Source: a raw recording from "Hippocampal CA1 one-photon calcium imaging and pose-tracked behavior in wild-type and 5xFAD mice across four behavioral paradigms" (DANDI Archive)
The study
A data collection, made for asking how hippocampal CA1 cells represent place, movement, objects and context across days, genotypes and drug treatments. This is one of 201 sessions from 47 mice; it was not chosen for what it shows and may be uneventful.

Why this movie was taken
Wild-type male mouse H08, 6 months old, untethered to any task, explores a 44 x 44 cm arena with four fixed objects, day 1 of 4. A head-mounted miniscope films dorsal CA1 through a GRIN lens; GCaMP6s (AAV) brightens as calcium rises. Left: fluorescence, fixed contrast. Right: local dF/F above each pixel's 30th percentile, diffuse background removed, black 0 to white +9.8%; field-wide changes show only on the left. Pixels 2.22 µm; 178 frames, each averaging 10 raw frames, about 0.34 s apart, 0 to 59.43 s (523 s into the session). Motion-corrected by the authors; lossy compression. The animal is not shown. Scored behaviour: mean speed 1-3 cm/s until about 28 s, then 1-10; rearing bouts mostly before 27 s, another 46.9-49.4 s; by the wall mostly until 29.5 s; centre mainly 29.5-40.8 and 53.0-59.4 s; object 2 at 53.3-54.0 s, object 3 at 58.0-59.4 s.

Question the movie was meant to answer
Which spots in the field change in brightness, when, and does this relate to the mouse's movement, position, rearing or object visits?

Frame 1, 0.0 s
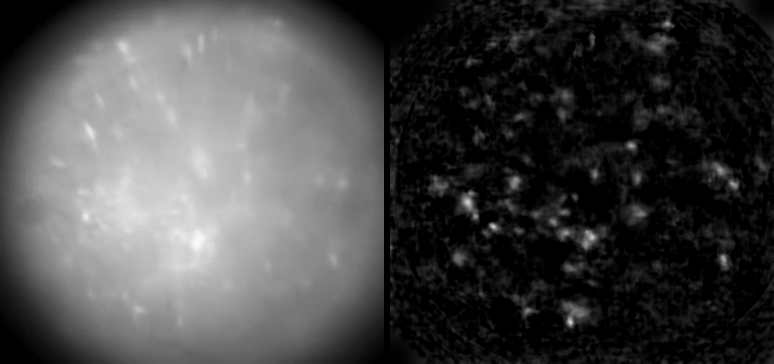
Pyramidal cells of dorsal CA1 are being filmed through a GRIN lens as a wild-type mouse explores an arena with four objects. They receive input from CA3 and entorhinal cortex, held in check by local interneurons. From other work, many of them fire bursts when the animal is in a particular place, and some rates also vary with speed, objects or behavioural state. A burst opens voltage-gated calcium channels; GCaMP6s binds the calcium and brightens within a few hundred milliseconds, then fades over a second or more, so each spot reports recent firing rather than single spikes. The recording asks whether these events follow the mouse's position, movement, rearing or object visits.

At the start, the mouse is slow and mostly near the wall, and CA1 activity is sparse: a few dozen small spots, probably somata or groups of overlapping cells, stand above their own low level while most of the field stays dark. The strongest lie in the lower half, with a few at the flank. Several cells bright in raw fluorescence are weak in dF/F, suggesting high resting signal or indicator content rather than current firing. Broad haze is probably out-of-focus neuropil and deeper cells. One frame cannot tell rising calcium from decaying calcium, nor link any cell to behaviour.

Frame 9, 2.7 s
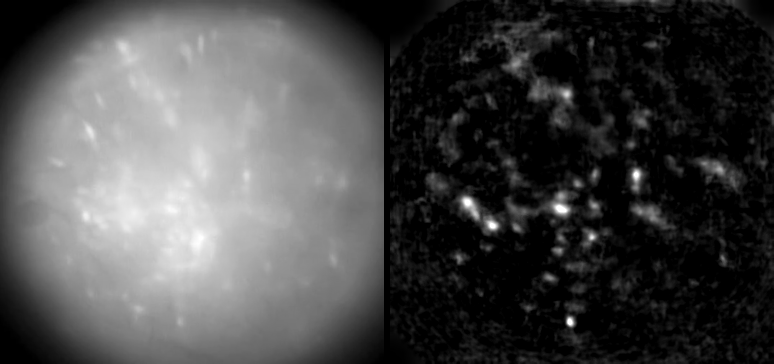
CA1 passes from scattered firing to a near-coincident burst. First a single cell near the lower edge brightens by 0.3 s, during a scored rear (0-1.0 s), and its raw signal peaks near 1.0 s. It then falls smoothly to about two thirds of that by 2.7 s, so one burst followed by calcium clearance is enough; it looks steady in dF/F until 2.4 s only because the display saturates. Several spots lit at the start, on the lower left and right flanks, meanwhile fade, as expected when firing stops.

Between 1.7 and 2.4 s a central cell and one in the upper field switch on, and by 2.7 s a pair on the left flank and a cell right of centre have strengthened too. Raw fluorescence rises around the centre and left, and soft patches spread beside the upper cell, probably active neuropil or deeper cells. Such clustering suggests shared input, perhaps a sharp-wave ripple in a slow mouse, but this frame rate cannot show that. Unequal changes across cells argue against simple focus drift. No rear is scored between 1.0 and 2.7 s, so rearing did not accompany these onsets; position is not shown.

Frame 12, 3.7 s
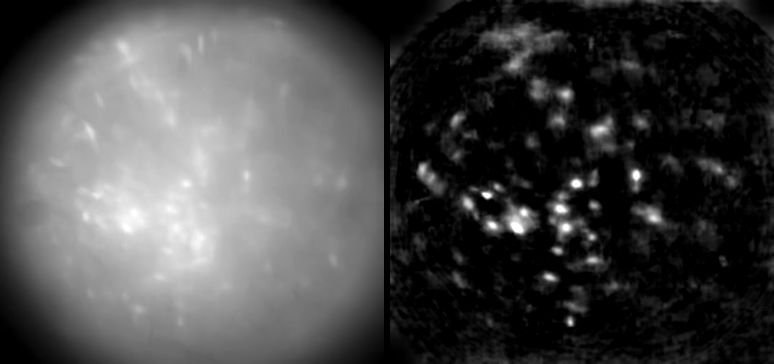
The burst becomes a population event: CA1 recruits many cells almost together. Near the left-flank pair, a cell toward the centre jumps from faint to bright between 2.7 and 3.0 s, and a neighbour and a third cell above the pair switch on with it, strengthening by 3.4 s. A cell above the central one climbs over the same frames, and one just below it brightens by 3.7 s. The raw signal rises in this left cluster too, so calcium really increased there.

Meanwhile the upper member of the left pair and the lower-edge cell fade, their firing probably over, while the cell right of centre stays bright. Broader patches strengthen in the upper field and on the far left flank, probably from deeper cells or neuropil.

A few cells led at about 2 s, but some 29 spots switched on between roughly 2.4 and 3.3 s, about twice the most expected from independently timed cells. That points to shared drive. A sharp-wave ripple lasts about 100 ms (PMC3704508), and a slow indicator with 0.34 s frames would smear it, so one or a few ripples remain possible. In mice exploring a new maze, however, CA1 ensembles also synchronise outside ripples, in step with theta (PMC12517686). The slow mouse is not rearing, and nothing here decides between them.

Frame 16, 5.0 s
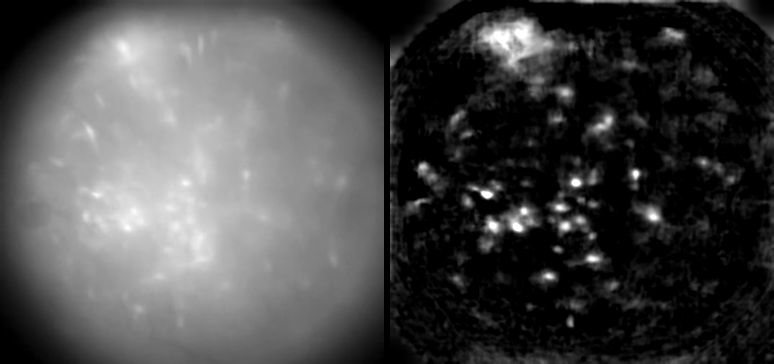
CA1's recruitment of new cells slows sharply after the burst, while a broad region at the upper edge becomes strongly active. Its signal climbs at each step from 3.7 to 5.0 s and covers many cell widths, with local raw fluorescence rising too. This fits a prolonged calcium rise in out-of-focus cells or a patch of neuropil, as earlier suspected of the faint patch there. A weaker patch near the upper right margin strengthens from 4.4 s; because both lie at the edge, tissue tilt or a focus change could contribute.

Below, the cell that led the burst at the centre weakens gradually, as expected when firing slows and calcium is cleared. The cell just above it, which switched on with the main burst and is the one I call central from here, stays bright. The cell above the left-flank pair strengthens and a thin extension brightens beside it by 4.7 s, perhaps a dendrite or an overlapping neighbour. The population is therefore not switching off together. The slow mouse gives no distinct behavioural change to match.

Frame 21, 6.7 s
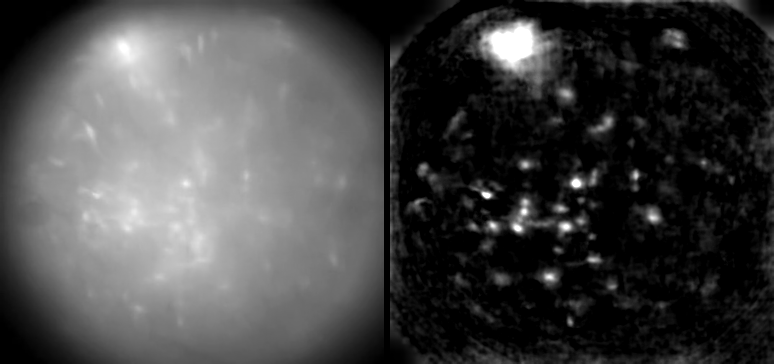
CA1's upper-edge signal draws together into one intense focus while most of the earlier active cells quieten. From 5.0 to 6.0 s the ragged patch fills in to a compact, rounded shape with a soft halo. In raw fluorescence it is about 105 µm wide at half height and reaches nearly 50% above its resting level by 6.7 s, far beyond the display limit. This could be a few strongly active, out-of-focus cells blurred together or a patch of neuropil; its width does not separate them. The fainter upper-right patch does not grow with it, which weakens a shared tilt or focus change. Three seconds of rising calcium implies repeated firing, staggered recruitment of several cells, or slow calcium entry.

The elongated upper cell, the cell right of centre and the left-flank cells fade gradually, as calcium is cleared. The central cell's raw signal is still climbing, so it keeps firing. New activity is modest: one cell in the left cluster gains a bright neighbour directly above it from 5.4 s, and another cell farther up appears around 6.0 s and strengthens. The mouse is scored as rearing from 5.1 s, but the upper-edge source was climbing before that, so the rear did not start it.

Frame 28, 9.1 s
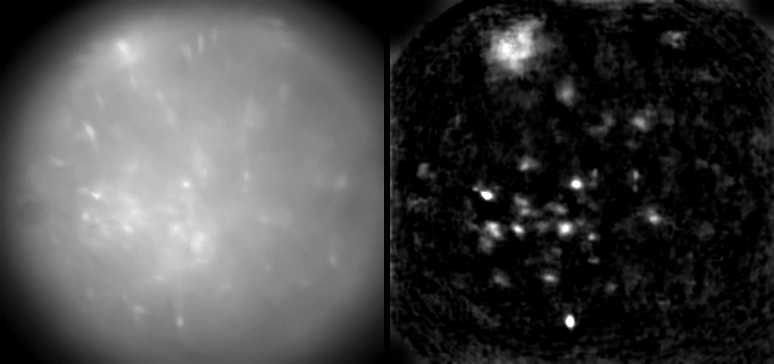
CA1's intense upper-edge focus is winding down while a few separate cells take up firing. Its raw signal holds near its maximum to about 7.4 s, then drops to nearly half by 9.1 s. It fades in place, as expected when firing stops and calcium is cleared. Aberrant calcium microwaves described after synapsin-driven AAV indicator expression are 200-300 µm wide and travel (PMC11265795); this source is about half that width and stays put, so it fits them poorly. The field-wide raw haze has fallen by about a tenth since 3 s, to a minimum near 8 s, so the focus was a local rise.

Near the lower edge, one cell jumps from barely visible to saturated between 6.7 and 7.1 s, with a sharp raw spot. Its raw signal peaks by about 7.4-8.1 s and is already falling at 9.1 s, so one abrupt burst suffices. It sits exactly where a cell fired at the start, so it is probably the same one. The left-flank cell steps up at 7.7 s, and a cell upper right of centre emerges gradually, clearest at 9.1 s.

The central cell stays bright but starts to decline, while the cells above it and much of the left cluster fade. These opposing changes point to cell-specific firing. The lower-edge burst falls at the end of one rear (5.1-7.2 s), as its first fell within another, but a second rear (7.9-9.1 s) brings no new burst from it.

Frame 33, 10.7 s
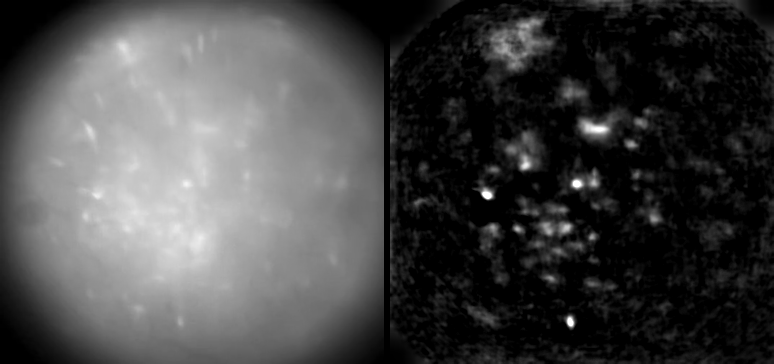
CA1 activity shifts to new sites while the upper-edge focus keeps winding down. Above and right of the central cell, a faint patch climbs at each step from 9.1 s into a bright horizontal bar by 10.7 s, and a matching band appears in raw fluorescence. Its gradual rise suggests repeated firing, and its shape suggests two adjoining cells or one cell with a proximal dendrite. A small cell to its lower right emerges from 9.4 s, and the central cell's right-hand neighbour also strengthens.

The cell up and left of centre brightens by 9.7 s, then dims slightly as a soft patch spreads above it, probably deeper cells or neuropil.

The upper-edge focus fades as one rounded source in raw fluorescence; its ragged, hollow look in dF/F probably comes from the local background subtraction, not from separate parts fading at different rates. Much of the left cluster decays. The central and lower-edge cells still look bright but their raw signals are falling, as calcium is cleared, whereas the left-flank cell holds its level and so probably keeps firing. The mouse stays slow and no rear is scored after 9.1 s, so these onsets have no behavioural match.

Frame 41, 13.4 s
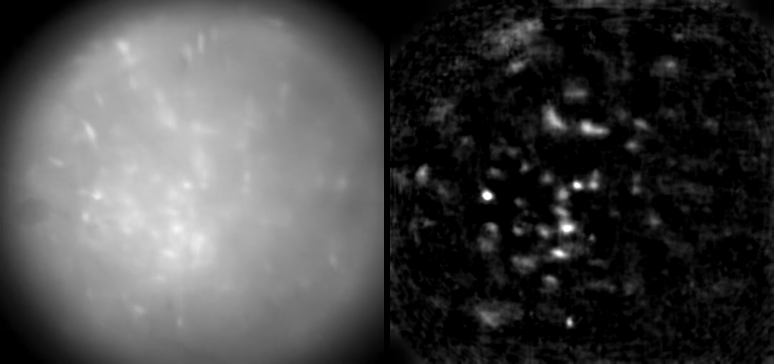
CA1 hands activity from its long-lasting central cell to a short column of neighbours below it. A cell just below and left of the central one is faint at 11.1 s and bright by 11.8 s. The cell at the column's foot strengthens from 11.8 to 13.1 s, and another beneath it by 13.4 s, with raw spots rising at both lower sites. This stepwise order suggests separate bursts rather than one synchronous event. Neighbouring CA1 place cells do not map neighbouring places (PMC12933062), so the downward order is probably incidental.

In the horizontal bar, the peak moves from the right to the left part by 12.1 s, favouring the two-cell reading, before both dim. An elongated cell to its left appears at 13.1 s and brightens, with a raw streak.

The upper-edge patch and the cell up and left of centre fade, and the central and lower-edge cells weaken, as calcium clears. The left-flank cell persists. The mouse is scored as rearing from 11.4 s through this interval. The first column cell was already rising by 11.1 s, so the rear did not start the sequence, though the later steps fall within it.

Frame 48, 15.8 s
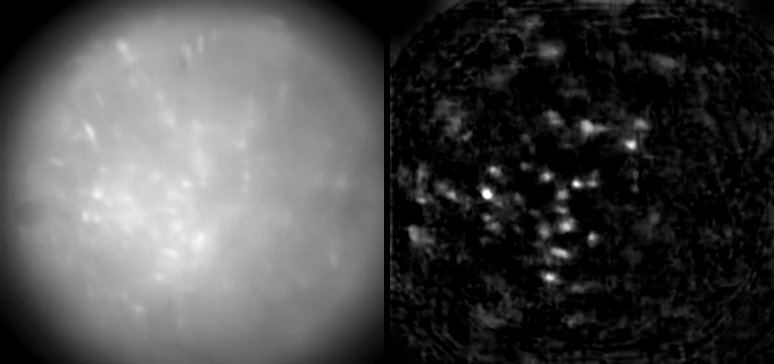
CA1 turns over again, with separate cells taking up firing as others fall silent. Right of the horizontal bar, a cell faint at 13.4 s strengthens from 14.8 s and is bright by 15.4 s, with a matching raw spot, so calcium really rose there. The neighbour up and left of the central cell brightens by 15.1 s. Below the column, another cell dips, then climbs steadily from 14.8 to 15.8 s as the cells above it weaken. This extends the downward order, but the simultaneous onsets elsewhere argue against a spreading wave.

The elongated cell beside the bar fades over about two seconds, and the lower-edge cell goes dark, as calcium is cleared. The left-flank cell dims until about 15.1 s, then recovers by 15.8 s, probably with renewed firing. Its neighbours and a far-left patch brighten in the last frame, though faint curved edges nearby allow for slight tissue movement. The mouse remains slow, with no resolved behavioural match.

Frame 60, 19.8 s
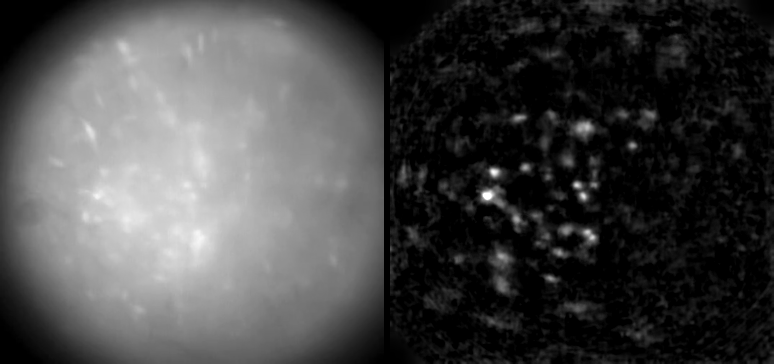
CA1 first quietens, then a second burst of firing builds on the left flank. Until 17.8 s, most cells in the column, its lower cell and the far-left patches fade gradually, as calcium is cleared without enough new spikes to replace it. By 18.5 s the left-flank cell suddenly swells in brightness, with a stronger raw peak, so it probably fired a fresh burst on top of its lingering calcium. The cell above it follows by 19.1 s, and the two small cells right of the column and one just below the central cell also strengthen.

A faint trail lengthens from the left-flank cell toward the column over about a second. A dendrite would fill with spike-driven calcium far faster, so successively active neighbours or neuropil are likelier. Two soft patches farther below appear by 19.8 s, probably out-of-focus cells.

The near-coincident onsets suggest partly shared input, but the central cell simply goes on decaying through them, so the drive reaches only some cells. The mouse stays slow, with no behavioural change resolved.

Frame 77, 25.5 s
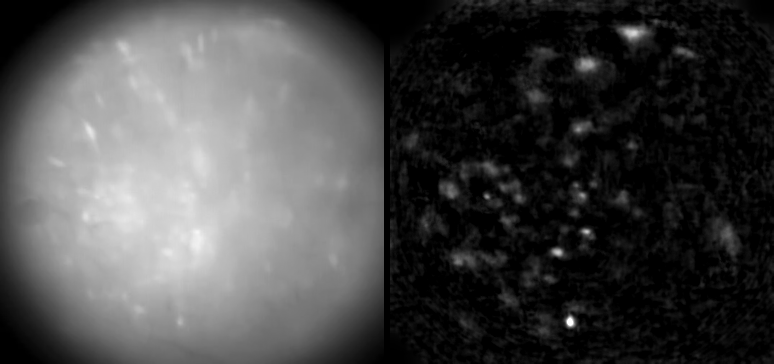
The second left-flank burst dies down while firing resumes in the lower-edge cell and at the far upper edge. The left-flank cell loses half its raw signal in about 4.4 s and little remains at 25.5 s. That is close to the usual fade of isolated transients in this mouse (about 4 s to half), so simple clearance after the burst is enough. The trail peaks beside the column near 21.8 s, after the left-flank cell has begun fading, which further favours separate neighbours over a dendrite.

The lower-edge cell is silent at 21.8 s but saturated by 22.8 s, with a sharp raw spot. Its raw signal peaks near 23.8 s and is falling by 25.5 s, again one abrupt burst. It occupies the same spot as the cell that fired at the start and near 7 s. A short rear is scored at 21.5-22.2 s, so all three bursts fall during a rear or within about half a second of its end. Other rears passed without one, so rearing alone does not drive it.

At the upper margin, two neighbouring sites brighten together from about 20 s; the right-hand one wanes after 22.8 s, while the left steps up again from 24.2 to 25.5 s, and another patch rises below it from 24.5 s. These opposing trends argue against a common focus change.

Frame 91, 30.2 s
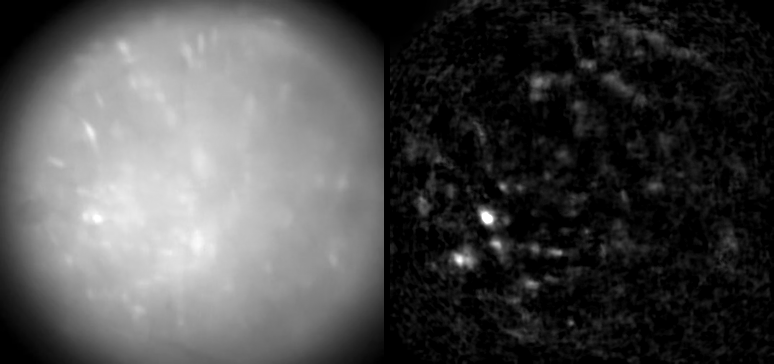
CA1 recruits a group of cells almost together during a short rear (25.3-26.3 s), then narrows to a small left-side group as the mouse speeds up and leaves the wall. About 15 spots switch on within a second from 25.2 s, slightly more than independent timing would give: a left-cluster cell jumps by 26.2 s, a lower-left patch strengthens, and the column-foot cell brightens. Rears over this period do not consistently bring such recruitment, so the coincidence may be chance. Most column cells, the lower-edge cell and the upper-edge sites then fade over several seconds as firing wanes and calcium is cleared.

Between 27.9 and 28.5 s the left-cluster cell's immediate left neighbour jumps in brightness, and it nears its raw peak by 29-30 s. Its first partner fades, so these are separate cells. Another cell just below appears by 30.2 s, while the lower-left patch persists.

This onset falls near the speed increase at about 28 s and begins before the move to the centre at 29.5 s, so entering the centre cannot have started it. A place- or speed-related response is plausible, but the same cell also rose more weakly near 16 s while the mouse was slow, which weakens a pure speed response. Faint edges along a bright upper-left cell cannot explain so local a rise.

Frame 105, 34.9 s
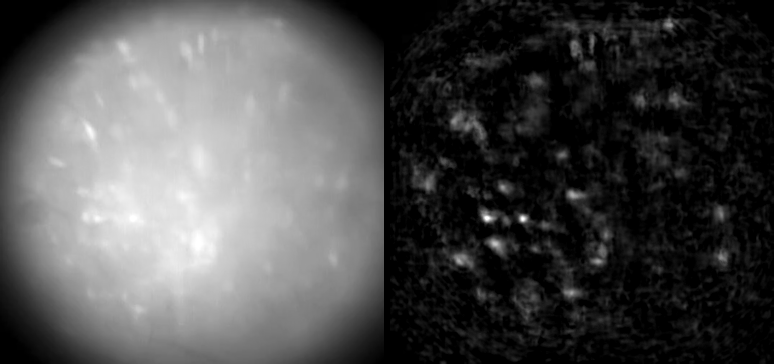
CA1 activity widens again, from the small left-side group to many scattered cells, while the mouse crosses the centre. The strong left-cluster cell fires twice: its raw signal falls by about 40% to 32.2 s, then climbs back almost to its first peak by 33.9 s before declining again. By 31.9 s its right-hand neighbour and a smaller cell beyond it switch on, with a matching row of raw spots; the farther one strengthens to 34.9 s as the nearer fades. The cell just below peaks near 33.2 s, and one near the centre near 32.6 s. From 34.2 s others join toward the lower edge and on the right flank.

The strongest cell's dip and renewed firing both occur within one stay in the centre, so it does not simply report being there. A smaller place field crossed twice, or changing speed, would fit, and the staggered peaks could reflect successive positions, but the path is not shown. Several cells that are bright at rest, including streaks in the upper field, gain contrast together and slowly; this looks like a focus or optical change, so I do not count it as firing.

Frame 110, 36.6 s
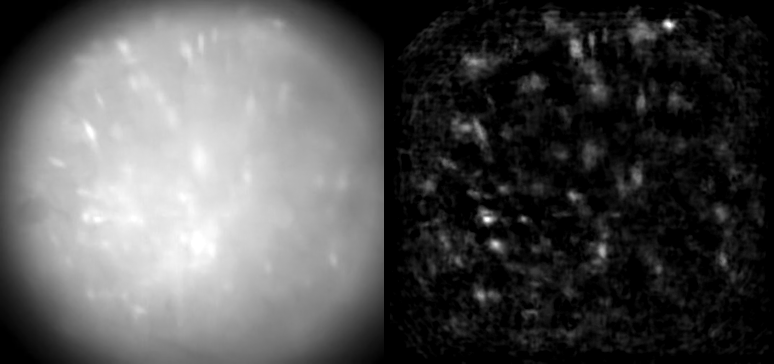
CA1 activity drifts from the lower-left group toward the upper and central field while the mouse moves faster, mostly in the centre. In the left cluster, the farther right-hand cell, the neighbour above it and a central cell dim stepwise, as expected when calcium is cleared without enough new spikes. The right-flank and lower-edge cells also weaken. The strongest left-cluster cell stays lit but declines, and the one just below climbs again to about 35.6 s before easing. That suggests renewed firing after its earlier peak near 33.2 s.

From 35.6 s, two soft patches build in the upper field and just above the centre, the latter with a clearer raw peak. A third site follows right of centre from 35.9 s, also with a raw spot. Their gradual, blurred growth suggests slightly out-of-focus cells, with possible neuropil. A spot at the upper right margin reaches strong brightness by 36.6 s. It is a different site from the margin cells active near 22 s, and it has climbed slowly since about 30 s together with about a dozen other resting-bright cells across the field, so a gradual focus or optical change is likelier than a fresh burst.

Raw haze across the field also rises by about 6% here, as the mouse reaches 6-8 cm/s. No object visit or rear is scored; changing position or speed remains a possible but untested explanation for the local onsets.

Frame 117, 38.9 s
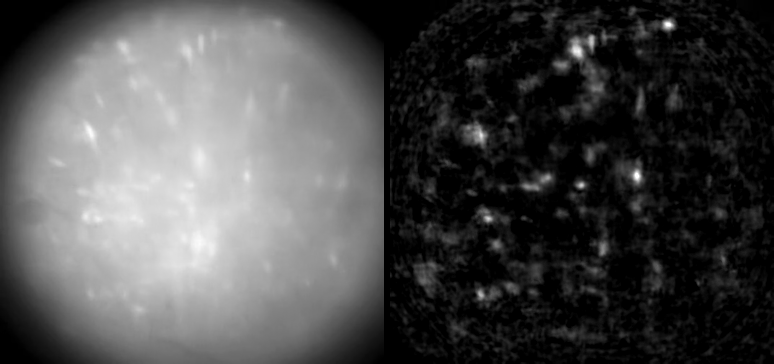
CA1 activity moves from the left cluster to a belt of cells across the middle of the field as the mouse slows in and around the centre. A faint patch between the left cluster and the central cell appears at 37.3 s and becomes a bent bar by 38.3 s, with matching raw texture, probably two adjoining cells or a cell with a proximal dendrite. A small central cell brightens by 38.3 s, then eases. The cell right of centre, rising since about 36.6 s, steps up again from 38.3 s to near saturation at 38.9 s, with a sharp raw spot, so it probably fired a fresh burst. It is the cell that was active in the first seconds.

The bright upper cell strengthens to 38.3 s with a lower-left neighbour beside it, but much of its gain follows the slow, shared rise of resting-bright cells rather than a transient of its own. The left-cluster cells fade stepwise, as does the blurred patch above the centre.

Raw haze peaks at 37.3 s and drops by about a tenth by 38.9 s, as mean speed falls from 6-8 to 1 cm/s. It therefore loosely follows movement; shared neuropil activity, blood flow or a focus change could link the two. The local onsets remain staggered and cell-specific, and could follow changing position, but the path is not shown.

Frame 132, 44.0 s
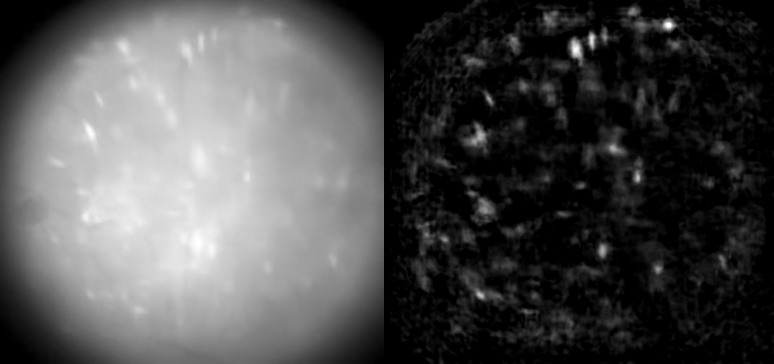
CA1 exchanges one set of active cells for another around the time the mouse leaves the centre, at about 40.8 s. The cell right of centre peaks near 39.6 s and then fades, losing half its signal in about 4.4 s, as ordinary clearance in this mouse predicts. Within the bent bar, the lower-left part fades from 38.3 s while the upper-right part rises to a peak near 40.3 s, so these are two cells. The small central cell fades slowly, and the soft patch below the upper cell also peaks around 40.3 s.

A new site above and left of the right-of-centre cell appears by 41.6 s, peaks near 43.0 s and eases by 44.0 s. The bar's upper-right cell lies where one fired near 15 s and 26 s, both times by the wall, and the right-of-centre cell also fired in the first seconds by the wall. Firing at both wall and centre argues against one simple place field for either, though position within the arena is not shown.

Raw haze brightens again by 43-44 s as the mouse speeds up. A spot near the foot of the column and the upper streaks remain bright with the slow shared rise, and the left-cluster spot becomes a mottled patch, so a focus change could mimic activity there; it cannot easily explain the staggered central transients.

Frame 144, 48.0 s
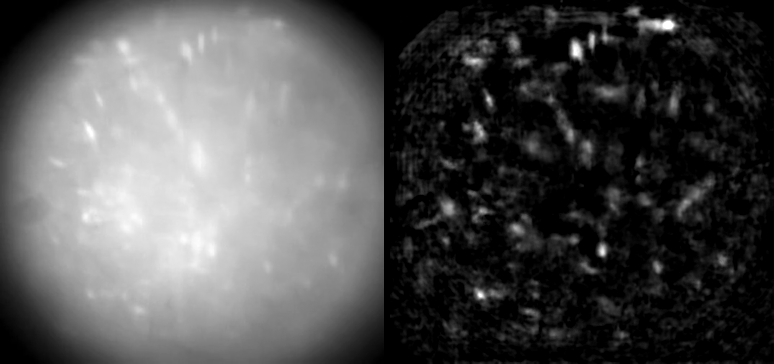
CA1 winds down its last central response, then lights a different, largely elongated set of structures as the mouse reaches a corner and rears from 46.9 s. The site above and left of the right-of-centre cell fades stepwise from 44.7 s and is almost gone by 47.3 s, as calcium is cleared. A horizontal band in the upper field emerges by 45.3 s and strengthens to 46.7 s, before the rear, so rearing cannot have started it. A bar at the upper right margin also lengthens abruptly at about 44-45 s.

From 46.7 s, at about the moment the rear begins, a diagonal chain leading down to a site above the centre brightens, and a diffuse right-flank patch resolves into a thin oblique line by 47.3 s. Raw fluorescence sharpens along the chain and in the left cluster, where a cell strengthens by 48.0 s. Active dendrites or rows of cells could explain this. Lateral tissue shift stays under about half a micrometre, but about a dozen resting-bright cells, including those near the column foot and lower left, reach their highest contrast now, so a focus change probably contributes.

The scored corner stay begins with the rear, so even a real response here could be tied to that place, to rearing or to neither.

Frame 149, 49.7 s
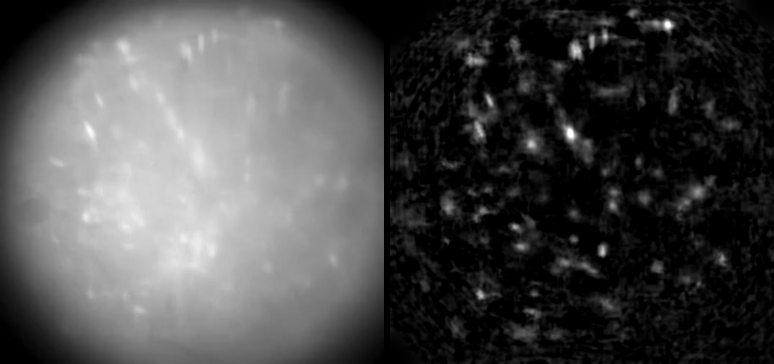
During the rear, CA1 concentrates activity from the diagonal chain into one cell-sized site along it, while much of the surrounding set fades. This site climbs steeply from 48.3 s and is near saturation by 49.0 s, with a clearer raw spot, while the upper part of the chain dims. That unequal change favours one cell firing a burst over the focus or tissue shift I stressed earlier, although slight movement may still contribute.

To its left, a soft patch gathers into a compact, haloed spot by 49.4 s, probably a slightly out-of-focus cell. A small neighbour below the cell between the left cluster and the column also appears by 48.7 s.

The left-flank, lower-left and upper-edge sites weaken gradually, as firing wanes, calcium clears or the shared optical rise eases. The chain site stays bright at 49.7 s, just after rearing ends at 49.4 s, as slow decay would allow. Its rise within the rear makes a rearing response plausible, but the mouse was also in a corner for just this period (46.9-49.5 s), so a place response fits equally well, and one event cannot distinguish either from chance.

